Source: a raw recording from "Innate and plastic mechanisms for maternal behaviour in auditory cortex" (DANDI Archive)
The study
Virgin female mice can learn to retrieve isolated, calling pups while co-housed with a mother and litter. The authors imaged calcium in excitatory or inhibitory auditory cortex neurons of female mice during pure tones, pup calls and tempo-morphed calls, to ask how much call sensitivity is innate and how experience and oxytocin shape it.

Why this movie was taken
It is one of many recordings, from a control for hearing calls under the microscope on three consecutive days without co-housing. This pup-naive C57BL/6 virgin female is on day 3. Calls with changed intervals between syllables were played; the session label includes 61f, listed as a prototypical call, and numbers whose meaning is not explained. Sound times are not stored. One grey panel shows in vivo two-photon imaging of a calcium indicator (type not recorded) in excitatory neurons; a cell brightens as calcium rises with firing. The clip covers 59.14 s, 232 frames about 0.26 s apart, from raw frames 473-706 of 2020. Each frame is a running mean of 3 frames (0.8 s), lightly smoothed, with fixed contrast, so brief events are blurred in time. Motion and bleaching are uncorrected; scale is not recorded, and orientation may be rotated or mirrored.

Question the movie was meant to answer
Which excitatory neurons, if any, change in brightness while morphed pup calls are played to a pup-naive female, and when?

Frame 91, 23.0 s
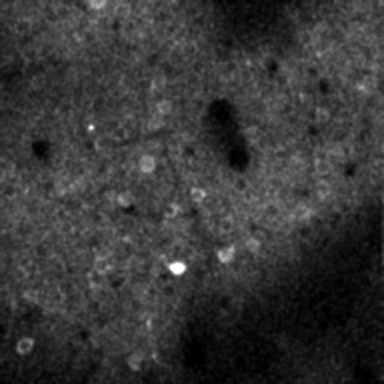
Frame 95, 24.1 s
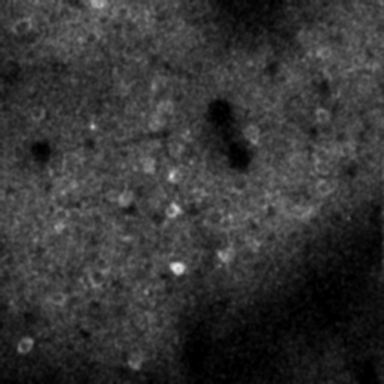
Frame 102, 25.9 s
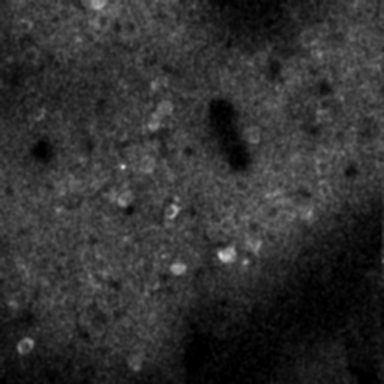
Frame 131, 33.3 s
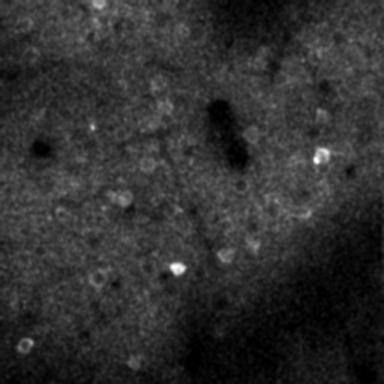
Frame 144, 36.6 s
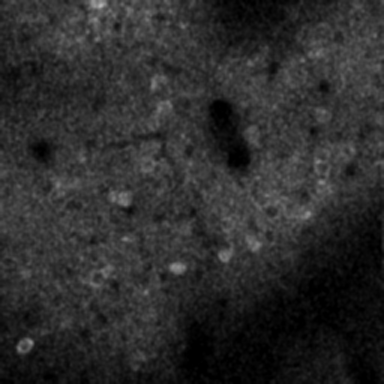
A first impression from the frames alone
At least three isolated puncta flare repeatedly at the same sites, many seconds apart. Seen: the punctum beyond the thin vessel-like line flares at 22.8-24.1 s and again at about 32.0-33.3 s. The one beside the first neuron is clear at 25.3-25.9 s and reappears at 56.1 s. The outer punctum is visible at 32.0 s and then strong at 56.1-59.1 s. The notes treated these as separate events. Established: apical dendrites of deeper pyramidal cells run toward the pia and appear as compact spots in a plane parallel to the surface, and they can carry regenerative calcium events. Inference: these may be fixed cross-sections of active apical dendrites or large axonal swellings, so the movie may contain a sparse dendritic population whose cell bodies are out of view.

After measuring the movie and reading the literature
Flickering dots are probably crossing nerve-cell branches
Three small spots in one mouse's auditory cortex really do light up again at fixed places within a minute; two look like thin nerve-cell branches cut across by the image and the third like part of a larger branching cell, an ordinary sight in such recordings, though the cause was not tested directly.

What could not be tested comes first: there is no depth stack, scale, raw frames or sound times, so no spot was traced to a cell body or tied to a call. Dendrite is an inference.

A two-photon plane cuts across dendrites and axons as well as cell bodies, and a neurite crossing it steeply looks like a dot that flashes when its calcium rises. All 3 of the 3 named sites do flash again. After correcting about a pixel of drift, A fires twice with centres 1.2 px apart, B fires strongly three times within half a pixel, and C fires in two well-separated episodes. Random sites rarely do this (0.4% with two events above z 8). The first reader missed one strong event of B. The set is not special: 16 small puncta in the clip, 6 of them recurrent.

The running mean lengthens events to at least three frames but cannot make repeats seconds apart or events of 4-11 frames. Focus is the more serious worry. A slow focus-like change at frames 85-90 precedes every strong event, its score correlates 0.28-0.42 with the spots, and resting contrast of A and B nearly doubles. Some onsets overlap a rise in that score. Yet other events come and go while the score is nearly steady, so focus probably decides which neurites are in view rather than causing the flashes.

A and B are compact without a halo, and B is anticorrelated with its bright neighbour. C differs: it widens with a halo when strong, and in another day-3 run shows a core with a crescent and V shape at the same place. It may be a branch point or a soma just out of plane, so grouping it with A and B is doubtful. A and B did not recur in either other movie of this field.

Indirect support comes from day 2: 2 of 297 pairs exceed r 0.8, and one pair 48 px apart fires together in 3 of 3 events. Shared input could also do this, and in the main clip 0 of 120 pairs reach r 0.8. Recurrent puncta appear in 4 of 5 other movies, including a pup-experienced female, so they are not particular to this condition.

Large axonal swellings remain possible for A and B. Deep origin and regenerative dendritic events are untested. The source paper could not be opened. The nearest opened paper, PMC8211867, already says that processes crossing the plane appear as small puncta. Nothing in kind is new; the use is a reminder not to count small dots as cells.

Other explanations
1. Axonal bouton or varicosity for A and B, about 20-25%: size and isolation fit. Against: fitted FWHM about 5 px is roughly a third of the 14-16 px half-maximum diameter of two ordinary somata, large for a bouton, and no beaded string is seen. Display smoothing widens the spots, and no scale is stored, so this is not excluded.
2. Soma or soma cap: unlikely for A and B (no halo at peak), about 35-40% for C.
3. Focus change making static structures appear: about 5% as sole cause. For: all strong events follow the change, scores correlate, and resting contrast nearly doubles. Against: spots fall back while the score stays high, and fire at different times. Focus may well gate which neurites are visible.
4. Photon noise: below 1% for events above z 7.
5. B as bleed-through from the bright soma beside it: against, r -0.29.

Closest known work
Nearest, opened: PMC8211867 (passages), two-photon calcium imaging in macaque motor cortex. It says processes that cut through the plane at an angle appear 'as small puncta'. Same: look and explanation. Differs: species, area, and dendrites traced to layer 5. Left as new: nothing in kind; only these instances in mouse auditory cortex.
PMC6974354 (passages opened): coupled soma, trunk and tuft signals in mouse V1 layer 5; cells traced.
PMC9233502 (passages opened): layer 2/3 tuft and basal dendrite calcium in mouse auditory cortex; anaesthetised, fear learning, dendrites chosen by eye.
PMC10192216 (passages opened): apical dendrite segments tracked over days in mouse V1; elongated ROIs.
PMC6664352 (abstract only): review of soma, axon and dendrite calcium signals.
PMC5614559 (abstract only): thalamic axon calcium in mouse auditory cortex, relevant to the axon rival.

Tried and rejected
Focus or motion as sole cause: rejected on decay timing, kept as a likely gate. B as part of the first bright neuron: rejected. A thin process flares with C at frames 219-224 (r 0.62, shift p 0.005), but only once and not in C's earlier events, so it is not claimed as C's dendrite. Persistence: 4 of 16 puncta match the other day-3 run within 4 px against 0.2 by chance (p below 0.001), but not A or B; day 2 gives 1 of 16 (p 0.20), another mouse 0 of 16. Seed maps gave no clear second crossing for A, B or C.
Processing: the 3-frame running mean lengthens events, so a single-frame flash would span three frames; A and B events of 4-11 frames, and repeats seconds apart, cannot come from it. Smoothing sets a minimum spot size, and saturation may widen C's last event. Only 232 of 2020 raw frames were seen, so recurrence rates are for one minute.

